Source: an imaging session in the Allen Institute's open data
# Somatostatin cells in visual cortex need something to see, and surge after the mouse detects a change

A mouse runs in front of a grey screen with its pupil wide, and sixteen inhibitory neurons in its primary visual cortex show almost no detectable activity. A film starts, and every one of them becomes more active than it was during the preceding hour of a visual task. These somatostatin (Sst) cells need visual input to respond strongly, but the picture alone does not set the size of their response. The same picture evokes about two and a half times its usual response just after the mouse has detected a change and been rewarded. It evokes less after a skipped flash, and a small shift of the eye can change which picture a cell prefers. The surge comes after the mouse has already made its decision.

The measurements below come from one session in one mouse. Results from other work are identified as such, and the proposed mechanisms were not tested here.

## The cells and the experiment

Sst cells are known from other work as a source of feedback inhibition. They collect excitation from surrounding pyramidal neurons, and many of them inhibit those neurons' dendrites. The excitatory synapses onto them strengthen during a train of spikes, so sustained input recruits them best. In visual cortex they contribute to the suppression caused by large stimuli (Adesnik et al., 2012, Nature). They also inhibit, and are inhibited by, interneurons that express vasoactive intestinal peptide (VIP). VIP cells favour weak stimuli and Sst cells strong ones (Millman et al., 2020, eLife).

The 16 cell bodies studied here lay 275 µm deep, around the lower part of layer 2/3, in a patch about 350 by 400 µm. They belonged to a 143-day-old male and carried the calcium indicator GCaMP6f, imaged 31 times a second in the Allen Institute's Visual Behavior project. Activity is given as a percentage rise in fluorescence, or as calcium events, which probably reflect bursts of spikes. Sparse firing could go unseen, as could cells that never brightened.

For an hour, one of eight natural pictures flashed for a quarter of a second every three quarters of a second. The picture repeated until it changed, and licking after a change earned water. Licking early postponed the change. About 4% of flashes were left out. Five minutes of grey screen came before and after the task, and ten repeats of a 30-second film ended the session.

The mouse knew these pictures from 19 earlier sessions. It detected 145 of 191 changes (76%), with a median reaction time of 0.43 s, and licked on 9 of 27 sham changes. It was impatient, beginning a bout of licks about every five seconds. It ran for only 1.4% of the task, but for about 40% of the final grey period and the film.

## Running alone does not recruit the cells, but a film does

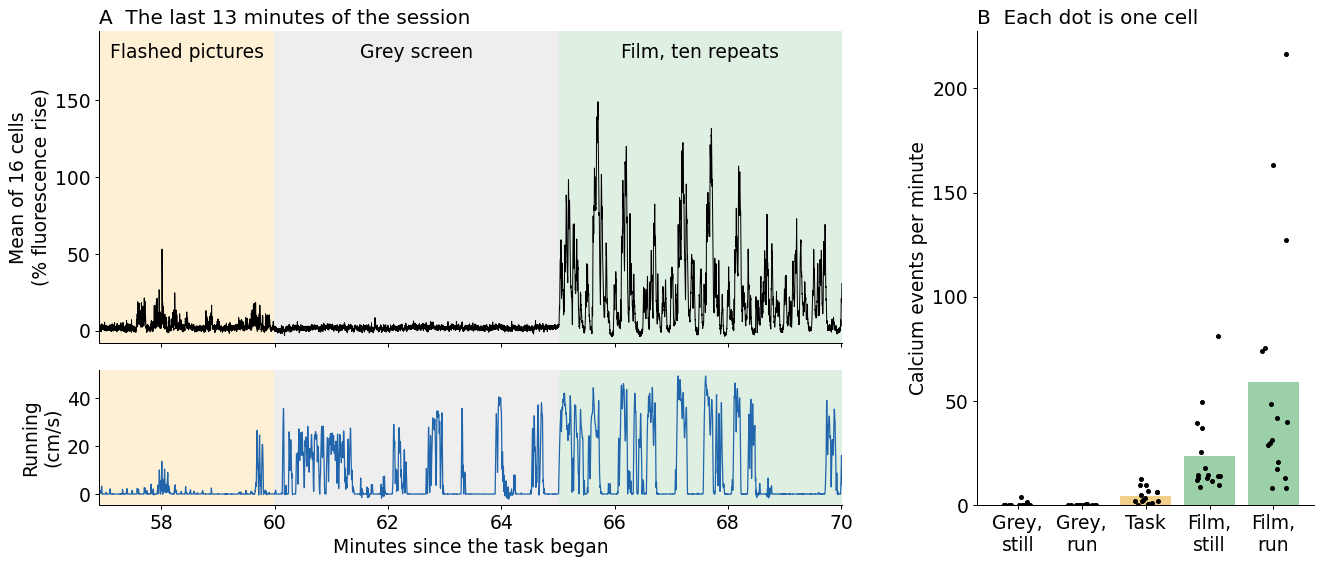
On the grey screen the cells averaged 0.26 events per minute. Twelve of the 16 produced none in nine minutes, and two cells supplied 35 of the 37 events. Running did not recruit them: mean fluorescence differed by only about 0.2% between running and standing. Nor did licking at the grey screen, which happened in 54 bouts. They may still have been firing slowly, since fluorescence dipped about 4% below the grey level at the film's weakest moment.

The task raised the rate to 4.4 events per minute, and the film to 38. The median cell reached a 17% fluorescence rise for its best picture and 99% at its best moment of the film. Film responses were also reliable, with a median correlation of 0.95 between the averages of odd and even repeats.

Running explains only part of the film's advantage. Cells produced 24 events per minute during the film while the mouse stood still, and 59 while it ran. That contrast exaggerates the effect, because the mouse tended to run during the most effective scenes. For the same moments of the film, fluorescence was about 1.5 times higher during running. Three cells more than doubled their response and three gained nothing. The still repeats came late, however, and allowing for repeat order left a gain of 1.2 to 1.4, no longer clearly beyond chance.

Other work found that locomotion raises Sst activity during visual stimulation but has little effect in darkness (Pakan et al., 2016, eLife). Here a lit but featureless screen was also insufficient, unlike in another study, where running activated most Sst cells even on grey (Dipoppa et al., 2018, Neuron). These cells may need patterned excitation from the local network before behavioural state has much to amplify. A continuous film should suit their strengthening inputs better than brief flashes do. The film was also less familiar, was seen with a wider pupil, and gave calcium more time to accumulate, so its advantage has several possible sources.

## Each cell prefers particular pictures

Responses began 65 to 100 ms after a picture appeared and peaked at about 260 ms. All 16 cells distinguished among the pictures. The typical cell gave more than half its best response to three of the eight, and its preferences held between the two halves of the hour (median correlation 0.80). From a single flash, the 16 cells identified the picture 70% of the time in held-out stretches of the task, where chance is 12.5%.

Their summed activity was uneven too: the strongest picture drove the group 3.6 times as much as the weakest, though only 1.6 times as much as the next weakest. Each picture presumably recruits its own pattern of inhibition. The cells probably inherit this selectivity from the pyramidal neurons they sample, which cover a limited part of the scene.

## The surge comes after the change has been detected

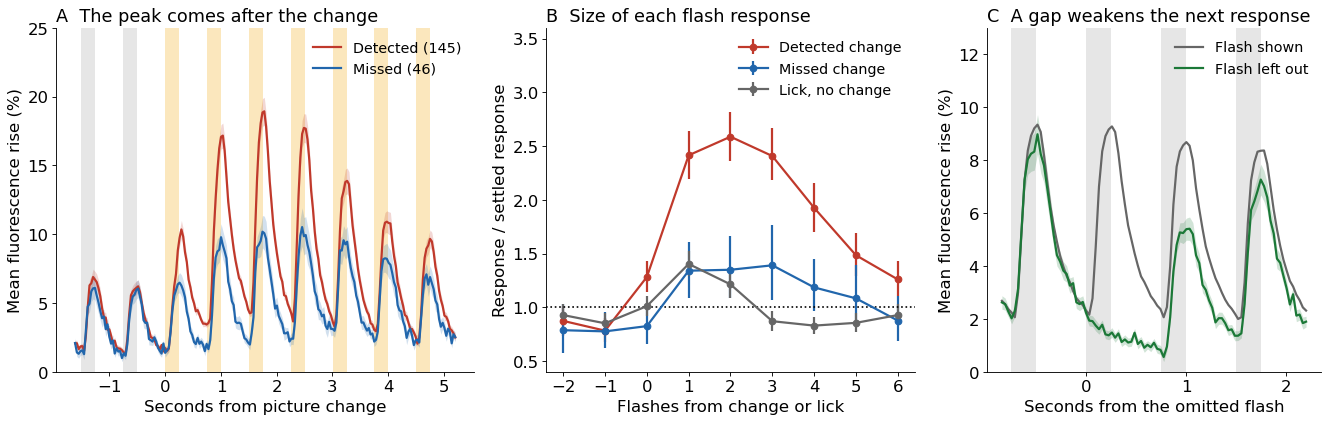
A useful yardstick is the settled response, the average response to a given picture from its seventh consecutive flash onward. Just before a detected change, the cells gave 0.8 times their settled response, as they generally did during pauses in licking. The changed picture evoked 1.3 times. The next three flashes, which showed nothing new, evoked 2.4, 2.6 and 2.4 times. The response was back to 1.3 by 4.5 s after the change. All 16 cells responded more to the second showing than to the first, and their summed response did so on 93% of detected changes.

For the first 170 ms, the summed response to a changed picture was no larger than that to a repeat. Extra activity emerged at about 200 ms, ahead of the lick but late enough to reflect its preparation. Most of the surge came while the mouse was drinking or had just finished. Activity on the flash before the change did not predict success (0.78 before both detections and misses).

The surge multiplied the visual response. Cells kept their picture preferences through it (median correlation 0.94), and identification of the picture improved from 68% to about 85%. On 25 occasions a flash happened to be left out during the surge. Fluorescence then kept falling, staying only 0.4% above its expected decay, against 14% when the picture appeared. Reward and licking alone thus produced almost nothing, which also argues against an artefact of brain movement. The surge still reached 2.1 times the settled response on 52 trials with no gaze shift and an almost motionless wheel. It persisted when the glow of surrounding fibres was fully subtracted.

Reward was not required for a smaller version. Unrewarded licks at an unchanged picture were followed by a response of 1.4 times the settled level. Missed changes, often followed by late licks, gave 0.8 on the first showing and 1.3 to 1.4 on the next three. On 23 misses without any licking, the second showing still reached 1.4, but the third was back to 1.0. A brief part of the delayed increase may therefore come from the change of picture itself.

A plausible mechanism for the larger part is a brief release of neuromodulators. The pupil widened by about 10% after a detection, peaking at 3.2 s, well after the cells' peak. Pupil dilation is known to follow activity in noradrenergic and cholinergic fibres (Reimer et al., 2016, Nature Communications). Acetylcholine is also known to depolarise Martinotti cells, a major Sst type, making them easier for pyramidal neurons to recruit (Obermayer et al., 2018, Nature Communications). Such a depolarisation could be invisible alone and yet enlarge every visual response. Stronger firing in the pyramidal neurons themselves would look much the same, and this task cannot separate reward from the long bout of licking that accompanies it.

## A missing flash weakens the next response

The cells did not signal the 177 omitted flashes. Their fluorescence simply continued to decay (panel C above). When the picture returned, the response was 67% of that in uninterrupted sequences matched for picture, position in the sequence and licking (95% interval 58 to 77%). Nearly every cell shifted in this direction. The exact size depends on the allowance made for calcium left from the previous flash: on the most conservative measure the response was 83%. One flash later it had largely recovered.

Simple fatigue predicts the opposite, since a longer rest should give a larger response. The mouse's behaviour does not readily explain the drop either. It began licking on 26% of the flashes that followed a gap, against 11% of settled flashes, and licking otherwise went with larger responses.

In this same task, VIP cells are known to ramp up their activity when a familiar picture is omitted (Garrett et al., 2020, eLife). They may therefore be inhibiting Sst cells most strongly just as the picture returns. Alternatively, each flash may leave the Sst cells' input synapses primed for the next, an effect that would fade during the gap. Priming would also explain why a second showing beats the first on missed changes. It cannot go on accumulating, though. In 27 long runs of one picture, responses slid from 1.2 times the settled level around the tenth flash to 0.8 by the thirtieth to fortieth.

## Eye position changes what the cells prefer

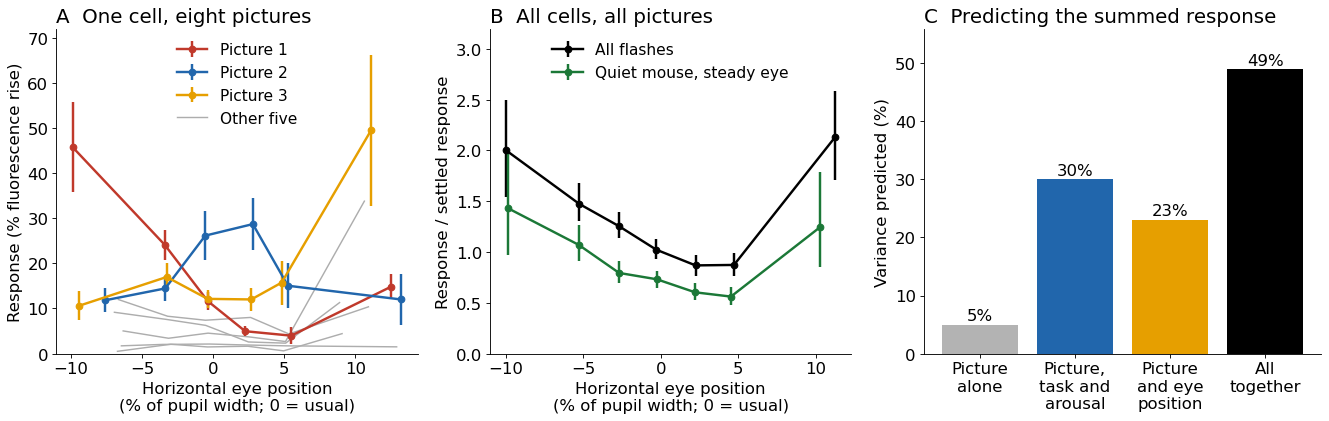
The mouse shifted its gaze sideways about 130 times in the hour. Between shifts the eye tended to drift back towards a usual position. These movements were small, typically about a tenth of the pupil's width, but they mattered greatly to the cells.

The cell in panel A, chosen as a clear example, preferred one picture with the eye to one side, another with the eye central, and a third with the eye to the other side. Across all cells and pictures, the direction and strength of such effects repeated between the two halves of the session. The correlation was 0.75, higher than in any of 200 comparisons with the eye record shifted in time. General arousal would not be expected to raise a cell's response to one picture while lowering its response to another.

Picture identity alone predicted only 5% of the flash-to-flash variance in the summed response, in held-out stretches of the task. Picture and eye position together predicted 23%, against at most 4% with a time-shifted eye record. Picture, task events, pupil size and movement predicted 30%, and adding eye position and recent gaze shifts raised that to 49%. For single cells, the average rose from 14% with the picture alone to 38% with everything included.

The probable mechanism is ordinary. Moving the eye slides a different part of the picture onto the region of retina that feeds these cells. If so, Sst cells, despite pooling many inputs, remain sensitive to small displacements of a scene.

More surprising, the cells were least active near the eye's usual position. On the tenth of flashes when the eye lay more than 7% of a pupil width to either side, responses were about twice those at the centre (panel B). Much of this may reflect arousal, since these flashes typically came 5 s after a gaze shift, against 48 s for central ones. The dip remained, at a lower overall level, when the mouse was quiet and its eye steady. After allowing for arousal, task events and time since the last shift, responses still exceeded expectation by 40% on one side and 21% on the other. Only the first excess was clearly beyond chance.

One guess is that the circuit has adapted to the exact retinal views it receives most often, so a displaced picture acts as a partly fresh one. That would contrast with layer 4 Sst cells viewing gratings passively, which respond more as a stimulus becomes familiar (Hayden et al., 2021, Journal of Neuroscience). With only eight pictures, the displaced views might also have contained more effective features by chance.

## The cells fluctuate together when they are driven

When one cell responded more than usual to a picture, the others tended to do so too. All 120 pairs were positively correlated, with a mean of 0.35, against zero when flashes were shuffled. One common fluctuation carried 40% of this variability, and the next largest only 8%. It persisted over seconds: the group's deviation on one flash correlated at 0.69 with that on the next, and at 0.26 with that 4.5 s later.

Measured behaviour accounted for only part of the coupling. Removing the effects of task events, arousal and eye position left a correlation of 0.26. Fully subtracting the surrounding glow, which may also remove real shared signal, left 0.21.

On the grey screen the mean correlation was just 0.07, but measurement noise could hide coupling between cells this quiet. The pattern across pairs barely repeated between the two grey periods (correlation 0.29, against 0.88 between halves of the task), so its lack of resemblance to the task pattern (0.04) says little. The shared fluctuation is probably a common change in the strength of visual drive, which becomes visible only when that drive is present.

## Neighbours respond to the same moments of the film

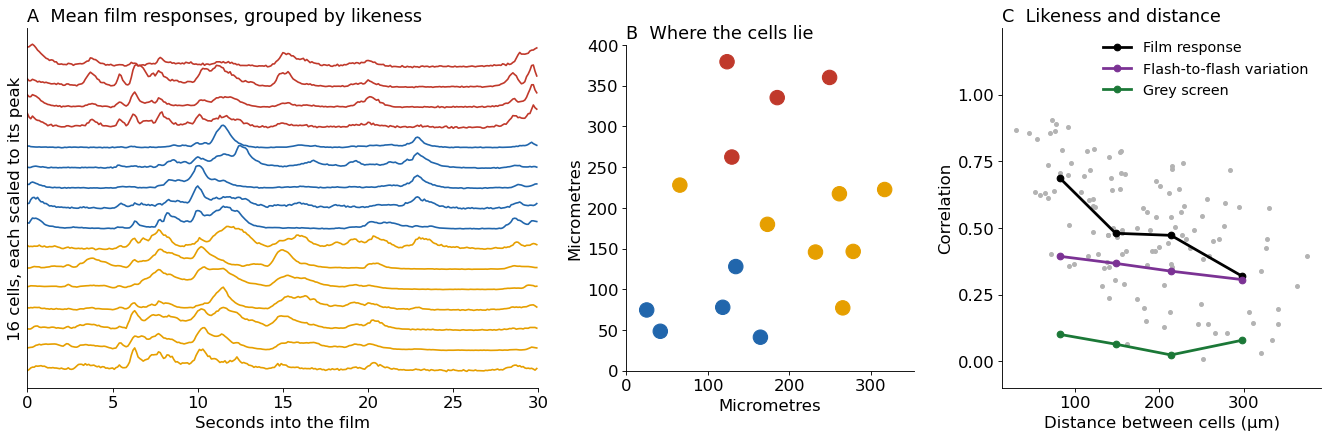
Cells less than 120 µm apart had film responses that correlated at 0.69 on average. For cells more than 250 µm apart the figure was 0.32. Shuffling cell positions produced so strong a dependence on distance less than once in a thousand tries. Shared background light does not explain it, since the values were 0.62 and 0.24 after that light was fully subtracted. Grey dots in panel C show the individual pairs.

Sorted into three groups by their film responses alone, the cells fell into three territories. Four cells at one end of the field responded strongly around the point where the film ended and restarted. Five in an opposite corner mostly shared a peak near 23 s. The boundary between the two larger groups moved when different repeats were used, so this is more likely a gradient than a set of distinct assemblies.

Other measures showed less spatial order. Flash-to-flash coupling fell only from 0.39 to 0.31 over the same distances. Preferences among the eight pictures showed no reliable gradient (0.24 for near pairs and 0.20 for far ones), though eight pictures make a coarse test.

The likely source of the film gradient is the cortical map of visual space, in which neighbouring cells view overlapping parts of the screen. Receptive fields were not mapped here. This reading agrees with the cells' sensitivity to eye position, since both suggest that each cell reports on a restricted part of the scene.

## What this suggests about the circuit

In this mouse, the local content of the retinal image appears to decide which Sst cells respond, while a signal shared across the patch scales their responses for seconds at a time. That scaling peaks after a successful detection and has almost no visible effect without a picture. If calcium tracks their output, these cells inhibit their targets relatively weakly while the mouse waits and as a change first arrives, and much more strongly while it collects its reward. Whether that timing aids detection, limits plasticity after reward, or simply balances stronger excitation remains a guess, because no pyramidal or VIP cells were recorded and nothing was perturbed.

